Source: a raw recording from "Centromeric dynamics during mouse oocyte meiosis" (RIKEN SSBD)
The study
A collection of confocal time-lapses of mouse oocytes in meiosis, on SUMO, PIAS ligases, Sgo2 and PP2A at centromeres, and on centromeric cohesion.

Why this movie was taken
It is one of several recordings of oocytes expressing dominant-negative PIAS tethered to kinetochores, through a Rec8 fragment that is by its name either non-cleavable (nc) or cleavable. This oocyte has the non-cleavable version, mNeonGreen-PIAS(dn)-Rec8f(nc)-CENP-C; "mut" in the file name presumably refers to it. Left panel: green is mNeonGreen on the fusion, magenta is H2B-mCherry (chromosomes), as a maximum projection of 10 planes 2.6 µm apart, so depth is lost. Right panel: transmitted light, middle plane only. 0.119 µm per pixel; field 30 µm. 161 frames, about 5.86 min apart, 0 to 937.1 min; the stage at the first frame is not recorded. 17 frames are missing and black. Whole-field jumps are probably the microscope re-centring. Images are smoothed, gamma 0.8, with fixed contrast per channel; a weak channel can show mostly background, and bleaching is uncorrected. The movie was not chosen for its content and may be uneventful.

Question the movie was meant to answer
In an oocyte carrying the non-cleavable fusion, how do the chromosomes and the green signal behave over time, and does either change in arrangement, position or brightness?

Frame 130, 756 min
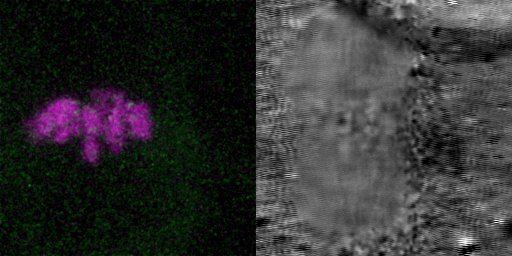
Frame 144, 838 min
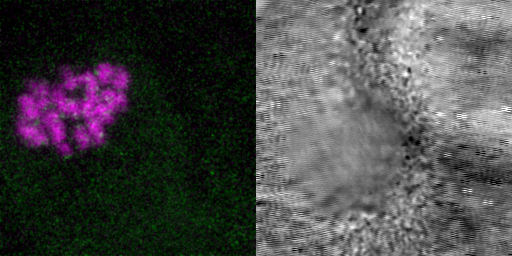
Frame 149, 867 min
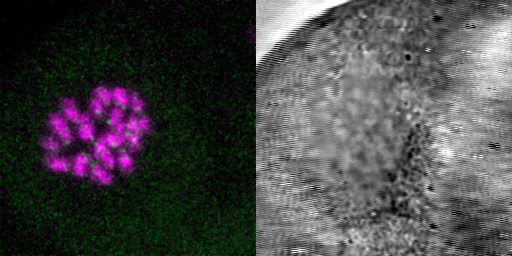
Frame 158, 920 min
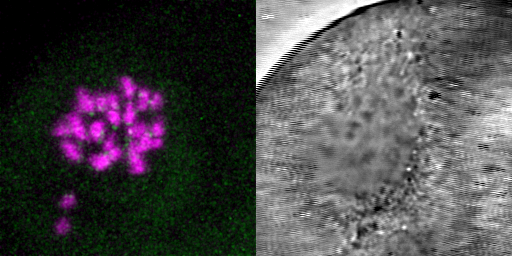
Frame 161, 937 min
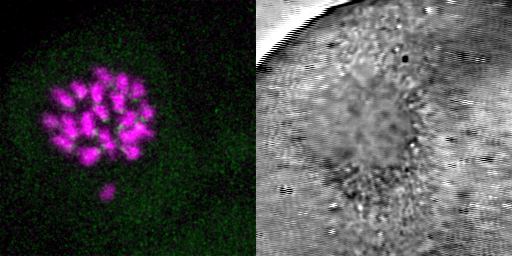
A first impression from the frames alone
Small chromosome bodies repeatedly leave and re-enter an otherwise held metaphase II plate, and later stay out. Frames show: two small bodies stand 7 to 8 µm to either side of the plate at 791-797 min and are no longer isolated by 814 min. Single strays follow at 820, 843 and 873 min, and one or two stay 8 to 13 µm out from 890 min while the plate holds. Each has about a quarter to a half of the H2B-mCherry of an average plate body. Established: metaphase II chromosomes normally hold steady positions, and chromatids freed by partial Rec8 loss scatter and realign (PMC6680117, PMC9858517, as cited in the notes). Inference: one sister pair lost centromeric cohesion, perhaps because PIAS(dn) stayed at kinetochores after anaphase I. The notes report strays in two other non-cleavable oocytes and almost none in the one cleavable oocyte compared. Oocyte ageing in culture and phototoxicity are rivals.

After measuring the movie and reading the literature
Loose half-chromosomes stray from a held egg plate
In one mouse egg carrying a blocker of the PIAS enzyme fixed to its kinetochores, one or two small chromosome pieces stand clear of an otherwise held row of chromosomes in 14 of the last 26 frames, probably because one sister pair came apart, though the cause is untested.

The deciding tests cannot be run here. The fusion's green signal on the stray bodies is within background, so one kinetochore cannot be told from two, and no movie carries the linker without PIAS(dn).

What is seen: this oocyte enters anaphase I at frames 68-69 and later forms a metaphase II plate that holds. From frame 136, about 400 min on, small bodies of chromatin stand clear of it: 14 of 26 late frames, against 0 of 34 earlier scorable ones. The contrast survives thresholds 40-95 with a 1.5 µm gap, but not the harshest setting with a small gap, which shatters the plate. Saturation and repeated frames do not explain it. Each stray is smaller than nearly every plate body, and the first two lie on opposite sides of the plate, as freed sisters pulled to opposite poles would.

What speaks against: the strays hold about 0.37 of a dyad rather than half, the last pair lie on the same side, and small components also occur while chromosomes spread at frame 88. A body count of the plate could not show a missing dyad.

The maximum projection cannot create the bodies, but it could create some of the story. One return is shown, between 137 and 138. Afterwards the plate tilts to roughly 40 degrees on a disc model, so a chromatid on the spindle axis could hide over it. Bodies just off the plate at 94-95 also leave the onset uncertain.

Small isolated bodies occur in all three scorable non-cleavable oocytes: this one, L3 (26/26) and L26 (7 to 19 of 21, by setting). The one scorable cleavable oocyte, L37, filmed the same day with anaphase I at about the same frame, shows 0-1 of 26, though it had stragglers while its plate was forming. L17 and L35 cannot be scored. Three against one does not establish that PIAS(dn) is the cause; culture ageing, which lowers Rec8 in ovulated oocytes, remains open.

The kind of event is known. PMC9858517, the nearest paper opened, filmed single chromatids that scatter and often realign after partial Rec8 loss. The likely source paper, Ding et al. 2018, was not accessible, but PMC12436617 credits it with showing that SUMO and PIAS keep pericentromeric cohesin after anaphase I. At most the lateness in one oocyte is new. I read this as a mild case of the expected phenotype.

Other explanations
1. Cohesion lost through long culture, imaging or oocyte ageing rather than PIAS(dn) (a rival for the cause), about 30%. For: late onset; total Rec8 falls over 6-12 h of in vitro ageing in ovulated oocytes (PMC8967304). Against: L37, same day, same interval, anaphase I at about the same frame, keeps its plate (0-1/26). One cell only.
2. Intact but small misaligned dyads, about 20%. For: components of 0.4-0.8 occur during spreading; 0.5 and 1.1 at frame 95. Against: smaller than nearly all plate bodies; paired appearance on opposite sides.
3. Chromosome fragments or polar-body DNA, about 7%. For: sizes below half a dyad. Against: polar-body DNA enters at 146-150 more than 20 µm from the plate centre, on the other side; the strays arise next to the plate.
4. Projection and tilt producing the later apparent returns, about 50% for events after 139; it cannot create the bodies. For: tilt rises to about 40 degrees. Against for 137 to 138: tilt of about 27 degrees would still leave a body at 8 µm visible outside the plate.

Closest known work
Nearest opened: PMC9858517 (passages). Partial Rec8 loss in metaphase II eggs gives single chromatids that disperse and often realign, filmed with H2B every 5 min. Same behaviour; different cause and faster (3 h).
Ding et al. 2018 (not in PMC, not opened; known through PMC12436617): apparently the same system and question, loss of centromeric cohesion when PIAS/SUMO is perturbed.
PMC12436617 (passages): cites that result; single chromatids after lost separase inhibition.
PMC12618256 (passages): Rec8 degradation gives up to four single chromatids in 1.5 h, with scattering.
PMC6680117 (passages): normal metaphase II attachments stay stable until anaphase II; the contrast case.
PMC8967304 (passages): in vitro ageing lowers total Rec8 and raises aneuploidy; supports rival 1.
Left as new: at most the late timing, in one oocyte.

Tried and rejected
Counting green kinetochores on strays: within background, no test of chromatid status. Counting plate bodies to see whether one dyad is missing when both strays are out: 14-20 bodies depending on the smoothing used, so it cannot decide between 19 and 20. Looking for two size classes in L3: one broad distribution. Saturation, duplicates and black frames as causes: excluded. L35 as a second cleavable control: still metaphase I. L17: plate out of field. Highest threshold with a small gap: breaks up the plate. My first draft said L37 divided earlier; the frames show about the same time. The remaining cleavable movies lay beyond the five-movie limit.

